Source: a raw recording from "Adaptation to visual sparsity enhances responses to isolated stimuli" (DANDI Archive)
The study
The authors image genetically targeted neurons of the motion-vision pathways in living, head-fixed Drosophila viewing light and dark patterns, and ask how these neurons adapt to stimulus sparsity, that is, whether contrast changes are rare and isolated or dense. The optic lobe has repeating columns, neighbours serving neighbouring points of the visual field, and separate ON (brightening) and OFF (darkening) pathways.

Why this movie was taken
It is one of many recordings collected to compare cell types and stimuli, not chosen for what it shows. Mi1 neurons (ON-pathway medulla cells) of a 2-7-day-old female express GCaMP6f (brighter = more calcium) and the light-gated activator ChrimsonR (genotype UASGC6f_UAS-ChrimsonR; R19F01). One two-photon plane (930 nm). Top: fluorescence. Bottom: change from each pixel's median in the clip (grey none, white brighter, black dimmer). About 59 s, starting 0.6 min into 10 min; 168 frames, each averaging 3 raw frames, about 0.36 s apart (rate inferred). Smoothed, background-subtracted; no further motion or bleaching correction. Stimuli, activating light and their times are not recorded; scale unknown. Speckle is photon noise; paired black and white edges may be tissue motion; faint stripes may be stray stimulus light.

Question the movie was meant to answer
Does Mi1 calcium change during the recording and, if so, when, where and in which direction?

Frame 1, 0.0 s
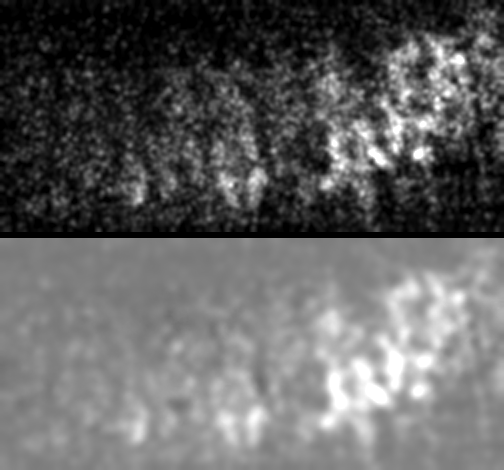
Mi1 neurons are ON-pathway cells of the fly medulla, one per column, so neighbouring arbors report neighbouring points in visual space. From other work, brightening lowers glutamate release from the lamina neuron L1, relieving Mi1 of inhibition through glutamate-gated chloride channels. Deleting that channel from Mi1 alone spares its ON responses, however, so parallel pathways and GABAergic inhibition also contribute (PMC6845231). Mi1 then depolarizes, calcium enters its arbors, and it releases acetylcholine onto the dendrites of T4, the ON direction-selective cells (PMC5435463). GCaMP6f follows that calcium, while ChrimsonR could let red light depolarize Mi1 directly. The recording asks whether, where and in which direction Mi1 calcium changes. How the cells adapt to sparse or dense contrast is the wider question.

The clip opens with Mi1 calcium already raised, and unevenly so: one cluster of neighbouring arbors lies far above its own clip median, a few isolated arbors along the same band are modestly raised, and most others sit near theirs. The comparison with the median matters, because raw fluorescence alone could reflect stronger expression or better focus there. A local visual ON response is the likeliest cause, but Chrimson activation or a decaying earlier response is possible, and bleaching could make any early frame look raised. No onset is visible, and the plane does not securely identify the medulla layer.

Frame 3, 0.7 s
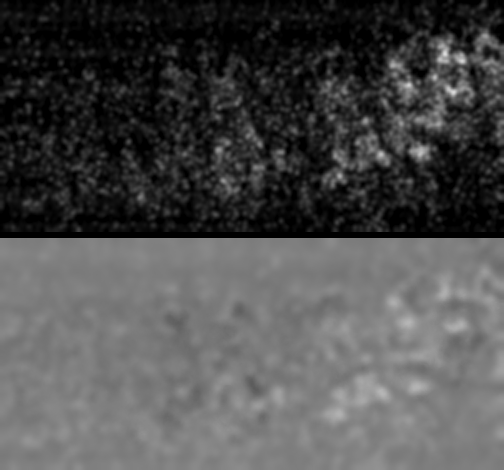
Mi1 calcium is falling back quickly, so the clip opened on the tail of a transient rather than on a sustained level. The active cluster loses much of its signal within the first 0.4 s and continues down by 0.7 s, when only patches of it remain modestly above their medians. The weaker, isolated arbors fall over the same interval and are now close to baseline.

Pumps and buffers are probably clearing calcium as entry through voltage-gated channels subsides, and GCaMP6f itself takes a few tenths of a second to dim. The drive could have ended because L1 resumed glutamate release, because Mi1's response to a brightening is itself transient, or because activating light ceased; these frames cannot separate them. Such a rapid fall to near-median levels makes bleaching a poor main explanation for the raised start. Slight tissue movement may alter individual spots, but would less easily explain the decline across separated arbors.

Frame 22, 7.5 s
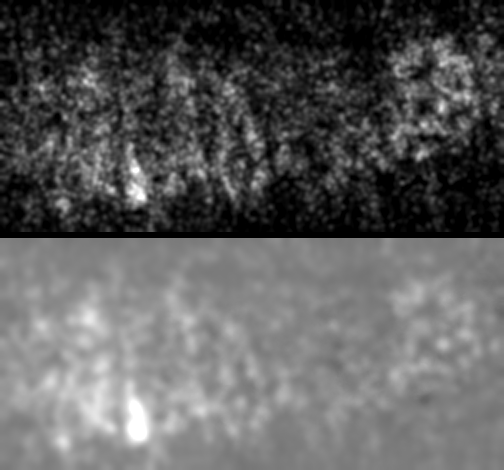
Mi1 calcium rises briefly along most of the band, drops to a low state, and then rises again from the end opposite the opening cluster. At about 1.8 s, arbors along most of the band brighten together, including many that were quiet at the start, and by 2.8 s this is over. For the next 2 s, mid-band and far arbors lie clearly below their medians, deepest near 4 s, perhaps because L1 glutamate is inhibiting them, or simply because this is rest and the median includes active periods. At 7.1 s the outermost columns lead a new rise. By 7.5 s the lead has moved inward, one tapering process far exceeds its neighbours, and the original cluster rises only modestly.

A large-area brightening, then a bright edge or bar entering the field of view from one side, would probably produce this, since each column reads its own point in space. Chrimson is not needed for either: a Mi1 recording without it in the same dataset shows a short band-wide rise, a low state and then an ordered rise at matching times after recording onset. Both rises here follow the arbors, unlike the faint stripes at 6.4 s, which may be stray light.

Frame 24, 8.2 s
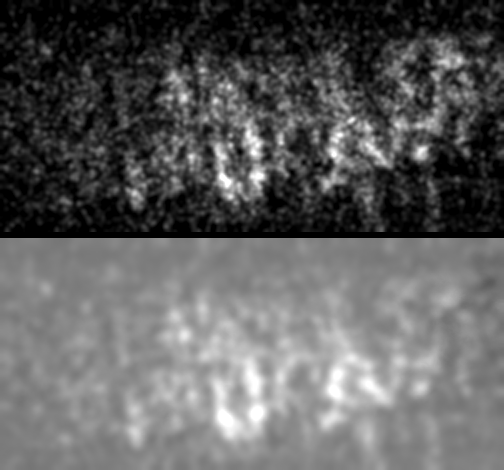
Mi1 calcium is passing from column to column along the band, toward the end where the opening cluster lay. The tapering process that dominated at 7.5 s is still high at 7.8 s, while arbors beside it and a mid-band ring join in. By 8.2 s that process has faded to less than half, its end of the band is near baseline, the mid-band ring is at its peak, and arbors farther along have risen. The arbors keep their places while activity changes hands, so tissue drift cannot explain the sequence.

A bright edge or bar crossing the retinotopic map would probably produce this, each column losing its L1 inhibition in turn and then recovering. The rise that began in the outermost columns at 7.1 s is the early phase of this sweep. Uniform Chrimson activation fits poorly, though successive separate flashes remain possible. In other work, T4 compares such staggered input from neighbouring columns to detect direction.

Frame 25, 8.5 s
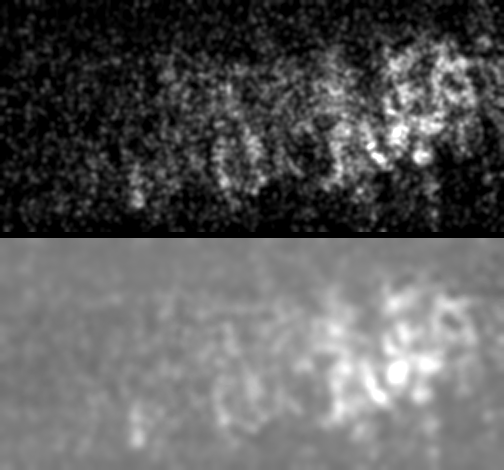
The Mi1 calcium sweep has now reached the columns at the far end of the band, where the opening cluster lay. Within one frame the mid-band ring drops to about a third of its excess. The next group along stays active, with its far-side slanting process strengthening, and the arbors beyond it, only modestly raised at 8.2 s, climb to be among the strongest in the plane. Rise and fall occur together in different cells that hold their positions, so this is neither a global gain change nor tissue drift.

This third ordered step favours a moving bright edge or bar over unrelated flashes, though timed flashes could still mimic it. Behind the front, L1 glutamate has probably returned, or Mi1's response has simply decayed. Several columns overlap partly because GCaMP6f dims more slowly than the voltage recovers. The tapering process toward the starting end remains modestly raised, perhaps from slower calcium clearance, so recovery is not perfectly uniform.

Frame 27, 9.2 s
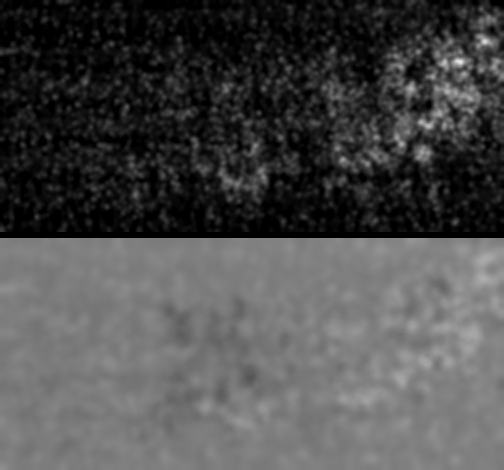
The Mi1 calcium sweep is leaving the imaged columns. The arbors that dominated at 8.5 s lose about half of their excess within one frame and nearly all of it by 9.2 s, and the slanting process beside them no longer stands out by 8.9 s. Meanwhile the arbors at the extreme far edge, near their medians at 8.5 s, rise at 8.9 s and are still slightly raised at 9.2 s. A late rise there beside falling neighbours fits an edge or bar moving out of the plane's visual field, though a fading common drive with slower clearance at the far end could look similar.

Calcium removal, with GCaMP6f's own decay, probably sets the remaining tail. Several mid-band arbors now sit below their medians, as at 4.3 s. Renewed L1 glutamate inhibition behind the edge could produce this, but the ring's lower rim is slightly raised beside darker sides, so a small tissue or focus shift probably contributes; undershoot remains unproven.

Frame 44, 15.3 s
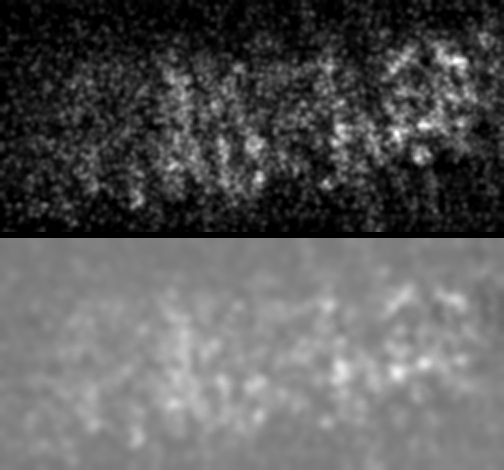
Mi1 calcium drops to a low state across the mid-band and far columns, returns weakly in a few separate groups, then rises almost everywhere. By 10.3 s arbors that had carried the sweep lie below their medians with no matching bright edges, and most remain low at 11.4 s. A small round process stays visible in both frames, so focus loss alone is unlikely. The mid-band dip at 9.2 s therefore looks like the start of a real calcium decrease; L1 glutamate during darkening could cause it, since driving L1 lowers Mi1 calcium in other work (PMC6079023), but simple rest below an activity-raised median would look the same.

Around 12-13 s a few mid-band and outer far-end arbors recover first, although a small tissue shift then makes the far end less certain. From about 13 to 15 s the columns just on the starting-end side of the ring are modestly active beside neighbours still below median, so the drive, or spontaneous activity, is local. At 15.3 s nearly the whole band rises, as at 1.8 s, except the extreme far edge. A large-area brightening is the likeliest cause: a Mi1 recording without Chrimson makes a comparable broad rise at about the matching time.

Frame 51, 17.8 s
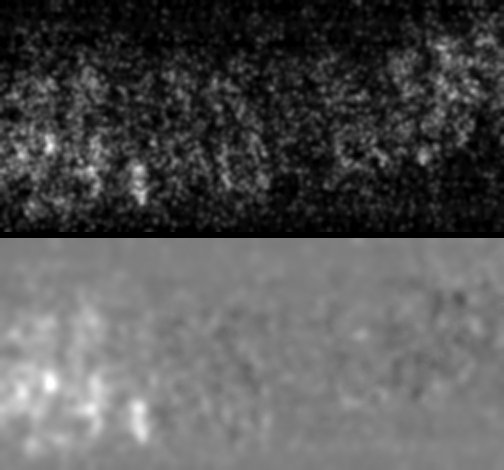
Mi1 calcium turns from a band-wide rise into an ordered sweep, running opposite to the one at 7.1-8.9 s. From 15.3 to 16.0 s nearly all columns stay raised. The extreme far edge, quiet during that broad phase, rises at 16.0 s as the first step of the sweep. At 16.3 s the far-end cluster peaks; by 17.0 s it is near its median while the mid-band ring and the arbors beyond it lead. The tapering process peaks at 17.4 s, and the outermost starting-end columns reach their own peak at 17.8 s as it fades, with the rest of the band at or slightly below median.

A bright bar or edge crossing the other way would probably do this, releasing each column from L1 inhibition in turn. A Mi1 recording without Chrimson goes through the same broad phase and reversed sweep, so visual drive suffices for both. The sweeps take roughly 1.5-1.8 s, so the same columns can carry either direction; in other work, selectivity arises downstream in T4. Paired dark and bright spots at the far end suggest slight tissue movement, so any undershoot there is uncertain.

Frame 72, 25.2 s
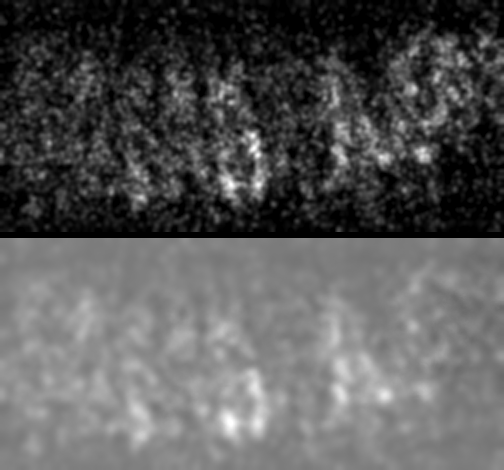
Mi1 calcium empties after the sweep, flickers back in separate column groups, then rises along most of the band. By 19.2 s the starting-end columns have lost their signal, and mid-band arbors lie below median until about 21.5 s. The small round process stays visible, so this is not simply focus loss.

The starting-end columns are equally dim yet sit near their medians, probably because they are seldom active and their median is close to rest. The mid-band deficit may therefore be return to rest from an activity-raised median, with no need for extra L1 inhibition.

The first group to recover is the one between the ring and the far-end cluster, with its slanting process, at 22.0 s. The mid-band ring takes over at 22.4-23.1 s, while the small round process and parts of the far-end cluster stay raised to about 24 s. By 24.1-24.5 s the ring and its neighbours toward the starting end are active while columns beyond stay quiet, so these episodes are local, visually driven or spontaneous. From 24.9 s even the starting-end columns are raised, and by 25.2 s the ring and the next group are among the strongest. A larger brightening would probably cause this, repeating the rest, local and broad order of 10-15 s; Chrimson could contribute.

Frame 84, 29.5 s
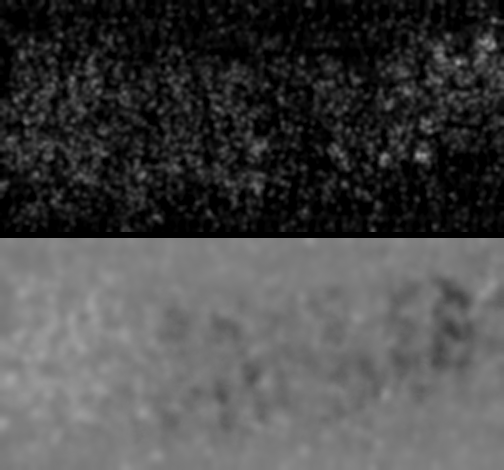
Mi1 calcium comes down from the broad rise, then passes along the whole band in a brief ordered sweep toward the starting end. The broad activity lasts through 26.3 s, by then weighted toward the far half. At 26.6 s it survives mainly in the mid-band ring and the columns toward the far end, and by 27.3 s most arbors are near median. At 27.7 s the far-end cluster and the group beside it rise again, with the extreme far edge. At 28.0 s these and the ring are strong while the opposite end stays quiet. By 28.4 s the tapering process leads with the ring still raised, and by 28.8 s the starting-end columns peak while the far end is near or below median.

The stepwise order matches the 16-18 s sweep but takes only about 1.1 s, so a bright edge or bar crossing that way, perhaps faster, is likely, and two regional flashes would not readily supply the intermediate steps. Uniform Chrimson activation cannot explain it.

At 29.5 s mid-band and far-end calcium is below median, while the last columns recruited keep a slight excess, consistent with later onset and incomplete clearance. Slight movement may exaggerate the far-edge dip.

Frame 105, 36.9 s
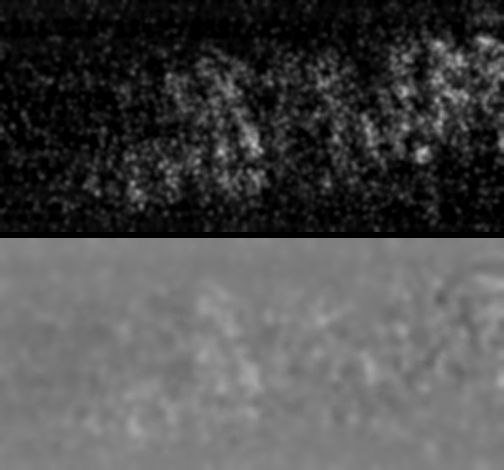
Mi1 calcium returns from its post-wave low to near median without another strong response, the longest quiet stretch so far. By 30.5 s the last-recruited columns have lost their slight excess, while mid-band and far-end arbors remain low. The deficit then fills in unevenly. The far-end cluster is modestly raised at 33.4-33.7 s, then settles toward median. The mid-band ring makes its own weak response at about 35.9-36.2 s and has mostly faded by 36.9 s, when only a trace remains there and in the tapering process.

Without strong ON drive, Mi1 probably drifts back toward resting calcium as L1 inhibition relaxes; the separate small rises could be weak local brightenings or spontaneous activity. The rise at 33.4 s is partly banded and diffuse, like stray light, but a frame later it follows the far-end arbors, so part of it is probably calcium.

The small round process fades and brightens repeatedly here, without matching its neighbours, so it is a weaker guide to stable focus than I assumed earlier. Mixed dark and bright far-end edges at 36.9 s also suggest slight movement.

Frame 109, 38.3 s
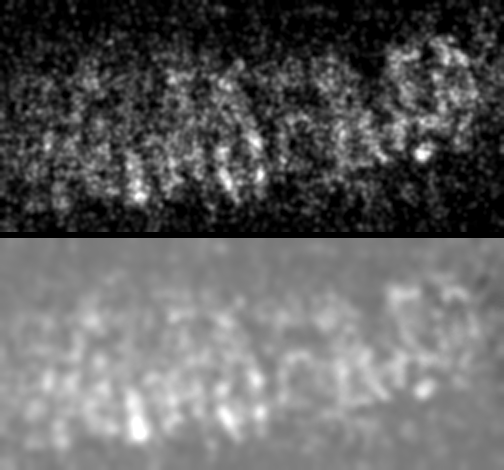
Mi1 calcium ends its longest quiet stretch with a rise that builds over about 1 s and has a spatial order. At 37.3 s the lower rim of the mid-band ring and the tapering process lead modestly, a fresh rise rather than a continuation of the ring's weak response a second earlier. The tapering process strengthens by 37.6 s. At 38.0 s it is the strongest arbor, and the starting-end columns are at or near their peak. By 38.3 s the outermost of them are already declining while the tapering process, mid-band ring and far-end cluster climb, leaving only the extreme far edge near or below median.

The early start at the starting end, with the far end last, suggests that L1 inhibition is lifted progressively from that side by a bright edge or bar, with enough overlap that most columns are briefly active together. A shared brightening with different column delays is also possible. Instantaneous, uniform Chrimson drive would not readily explain the stagger, but could add to the broad phase. Resolved arbors carry the starting-end rise, so stray light is at most a minor part of it. The strong response after rest shows Mi1 remains responsive, but without stimulus timing it cannot demonstrate adaptation to sparsity.

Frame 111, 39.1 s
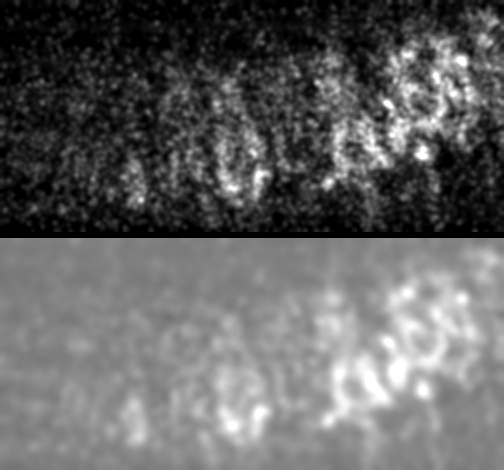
Mi1 activity continues as a sweep toward the far end, the same direction as the one at 7.1-8.9 s. By 38.7 s the outermost starting-end columns are down to about half of their peak, while the tapering process and mid-band ring are at their strongest and the next group along climbs. By 39.1 s the tapering process has dropped to about half and the ring is falling, the next group and far-end cluster are the most active in the plane, the starting end is close to median, and the extreme far edge has risen.

A bright bar, or a bright area whose trailing edge is moving off, would probably do this, with L1 inhibition returning first at the starting end. Because far-end calcium climbs while starting-end calcium falls, a common drive merely decaying at different rates is insufficient, and uniform Chrimson activation fits poorly. From the starting-end peak at 38.0 s to the far-end peak at 39.1 s the handover takes a little over 1 s, with wider overlap between columns than in the earlier sweep.

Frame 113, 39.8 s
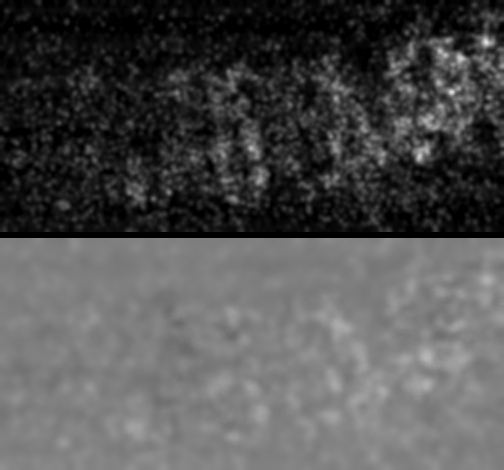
Mi1 calcium is now collapsing in the last columns the sweep reached, and no new group takes over. By 39.4 s, one frame on, the next group along and the far-end cluster have lost about half of their excess, with the small round process fading more slowly. By 39.8 s nearly the whole band is near median, with only weak traces toward the far end. The extreme far edge holds its modest excess for one more frame but never leads.

Calcium entry has probably stopped, leaving clearance and GCaMP6f decay to set the tail. Starting-end columns fell first, then mid-band, then far end, which still fits a bright region's trailing edge leaving. However, the last two groups fall together, so a stimulus ending everywhere, or Mi1's own transient decay, could explain this final step. Mid-band and far-end arbors are not yet clearly below median, and fine dark and bright stripes in the far-end cluster may be slight movement.

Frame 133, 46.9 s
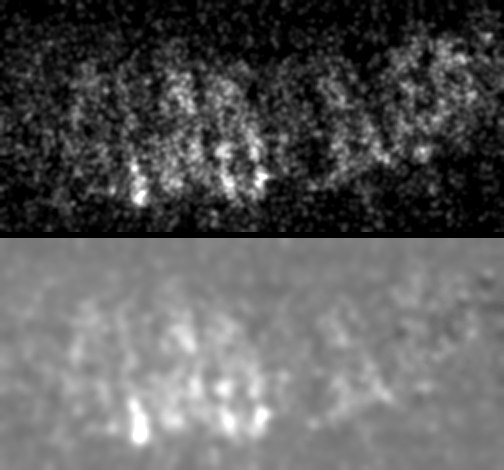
Mi1 calcium rises briefly across the band, falls to its low state, then begins another sweep from the starting end. At 40.8 s nearly all arbors are raised, the mid-band ring's lower rim most, so the collapse at 39.8 s was only a pause. By 42.2 s mid-band and far-end arbors lie below median, and they recover slowly through 44.4 s, probably as darkness-related L1 inhibition eases or simply at rest.

At 45.8 s the near side of the far-end cluster is moderately active while arbors just beyond it stay below median. Such a sharp border fits columnar, retinotopic drive, not uniform Chrimson activation. Meanwhile the outermost starting-end columns have begun to rise. They lead the plane at 46.2 s, the next columns and the tapering process lead at 46.5 s, and by 46.9 s the tapering process, mid-band ring and the columns between them dominate while the outermost have faded. This order repeats the opening steps of the 7.1-8.9 s sweep, so a bright bar or edge moving toward the far end is likely, with the far-end response a separate event beforehand. The strength of the response argues against bleaching or lasting loss of responsiveness.

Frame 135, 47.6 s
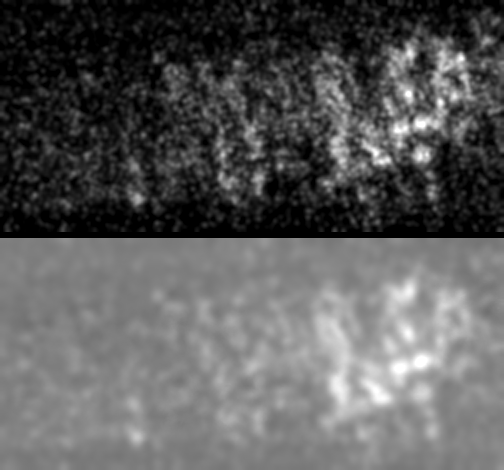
Mi1 activity continues toward the far end in ordered steps, retracing the 7.1-8.9 s sweep. At 46.9 s the tapering process and mid-band ring lead. By 47.2 s the tapering process has lost about half of its excess, the ring is at its peak, and the next group and its slanting process rise to join it. By 47.6 s the ring has faded, the next group stays high and the far-end cluster has joined it, while the starting end is near median apart from a trace in the tapering process.

A bright bar or edge moving toward the far end would probably do this, lifting L1 inhibition column by column, though timed flashes could mimic it. Because far-end calcium climbs as the starting end falls, uniform Chrimson drive or unequal decay fits poorly. The near side of the far-end cluster responds moderately at 45.8 s and more strongly at 47.6 s, so a recent response does not silence it; without stimulus times, this cannot measure adaptation.

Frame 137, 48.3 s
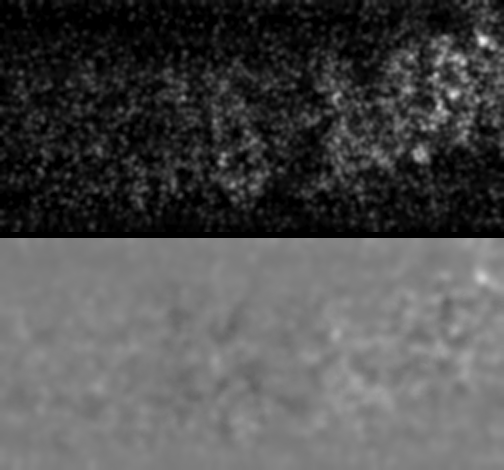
Mi1 calcium finishes its sweep by running off the outer end of the imaged columns. At 47.9 s the next group and slanting process have lost most of their excess, while activity in the far-end cluster has weakened and shifted toward its outer side and the extreme far edge, which was near median at 47.6 s. By 48.3 s most of the cluster is near median and the far edge as a whole has faded, except for one small process there that keeps the excess it gained a frame earlier.

This late outer rise supports a bright bar or edge leaving the plane's visual field, as at 8.5-9.2 s, better than a stimulus ending everywhere, the alternative I kept open for the 39.8 s collapse. The lingering signal rests on one small process, though, and mixed dark and bright spots in the neighbouring cluster suggest slight movement. Behind the front, returning L1 inhibition or Mi1's own transient decay probably ends calcium entry; mid-band arbors are only marginally below median, so undershoot is not established.

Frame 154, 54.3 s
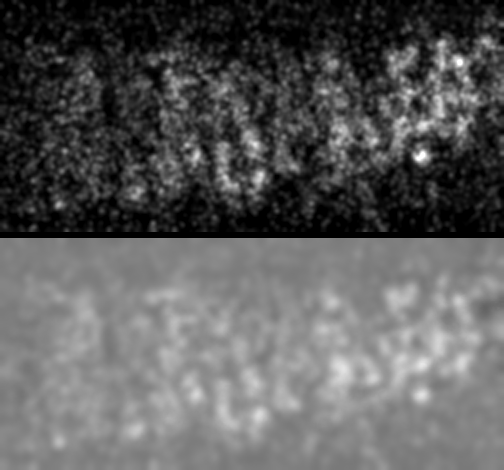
Mi1 calcium drops to its low state, returns in separate column groups, then rises almost everywhere. By 49.3 s mid-band and far-end arbors lie clearly below median without matching bright edges, so this looks like a real fall, from L1 inhibition or rest. They refill around 51-52 s, and the ring's side leads at 52.2 s. At 53.3 s columns beside the ring, toward the starting end, and the outer part of the far-end cluster are modestly active while the group between them stays low. One narrow bar or uniform Chrimson drive would not readily produce that gap; separate bright patches or spontaneous activity could. By 54.3 s nearly every column is raised except the extreme far edge.

Low state, local activity and broad rise match 10.3-15.3 s, about 39 s earlier, the local activity least closely. So do the broad rise at 40.8 s and the far-end sweep at 46.2-48.3 s, suggesting that a fixed stimulus sequence is repeating. The opening transient, matching 39.1-39.8 s, was therefore probably a sweep's tail. If so, a sweep toward the starting end should follow. Similar responses on repeat argue against lasting loss of responsiveness.

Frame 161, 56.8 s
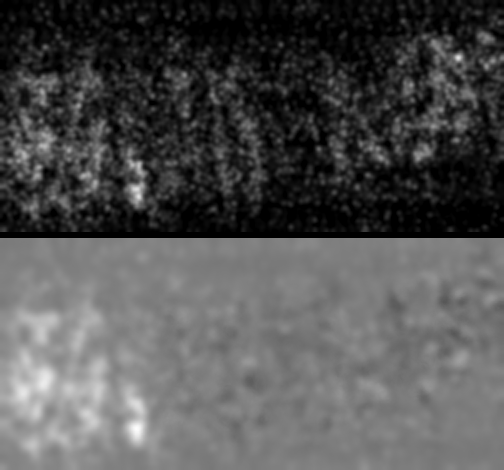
Mi1 calcium turns from the band-wide rise into an ordered sweep toward the starting end, as predicted if a stimulus sequence repeats. Nearly all columns stay raised through 55.0 s, when the extreme far edge, quiet until then, rises as the sweep's first step. At 55.4 s the far-end cluster leads; by 56.1 s it is close to median, while the mid-band ring and arbors beyond it dominate. The tapering process peaks at 56.4 s, and at 56.8 s the outermost starting-end columns reach their own peak as it fades, with the rest of the band near or slightly below median.

Each step follows its counterpart at 16.0-17.8 s by about 39 s. Such timing makes spontaneous activity unlikely and strongly favours a repeated bright bar or edge, probably lifting L1 inhibition column by column. Uniform Chrimson drive still cannot explain the order. Mi1 preserves this spatial sequence on repeat, and peak calcium in most column groups is within about 10% of the earlier pass, so there is no obvious loss of response, although sparsity adaptation remains untested. Mixed far-end dark and bright spots suggest slight movement, so undershoot there is uncertain.

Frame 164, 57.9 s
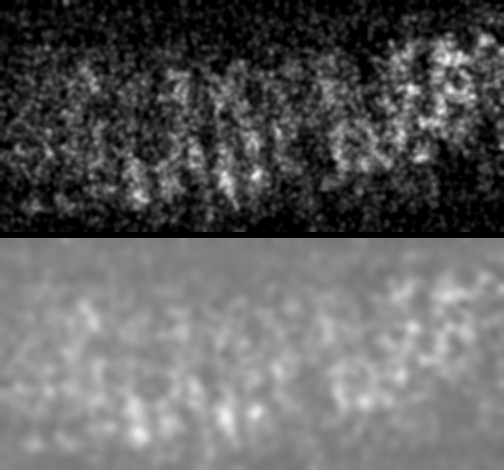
Mi1 calcium drains from the last columns of the sweep, then rises along almost the whole band at once. By 57.2 s the starting-end columns have lost about half of their excess, while some mid-band and far-end arbors dip below median. By 57.5 s little remains except in the tapering process and a trace beside it. At 57.9 s the tapering process, starting-end columns, mid-band ring and far-end cluster are all raised, with no ordered lead visible at this sampling.

A large-area brightening that briefly lifts L1 inhibition everywhere is likely. Near-simultaneous recruitment also suits Chrimson activation, which cannot be excluded here, but similarly short band-wide pulses occur in a Mi1 recording without Chrimson. Stray light may add a diffuse component, but the strongest rises follow resolved arbors.

At the counterpart moment, near 18.8 s, Mi1 calcium was falling below median with no such rise, so the 39 s repeat breaks here. A different next stimulus is the simplest reason. The strong rise so late argues against cumulative loss of responsiveness.

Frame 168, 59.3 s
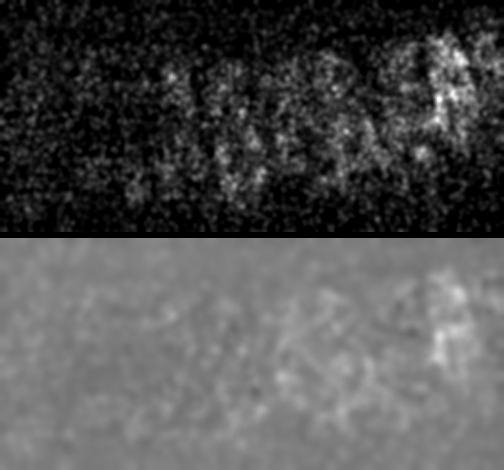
Mi1 calcium falls back from the brief band-wide rise, faster in the starting-end and mid-band columns than in the far-end cluster. Within one frame, by 58.2 s, the tapering process and ring lose nearly half of their excess, while the outer far-end cluster and small round process are higher still. By 58.6 s the starting end is near median and the mid-band only weakly raised. By 59.3 s the starting end is quiet, the columns beyond the ring keep a weak, diffuse excess, and the outer side of the far-end cluster is still modestly raised, having stayed so throughout. A short, large-area brightening ending, or Mi1's transient decay, would explain the general fall; a brief Chrimson flash also could. The lasting far-end excess looks more like a local drive, although neighbouring dark spots suggest slight movement.

Mid-band arbors do not enter the low state seen at 19.2-21.3 s, so the 39 s repeat does not hold here.

Overall, Mi1 calcium changes repeatedly, both up and down, through band-wide rises, local responses and sweeps in both directions. The sweeps are best explained by retinotopic ON drive; adaptation to sparsity remains untested.

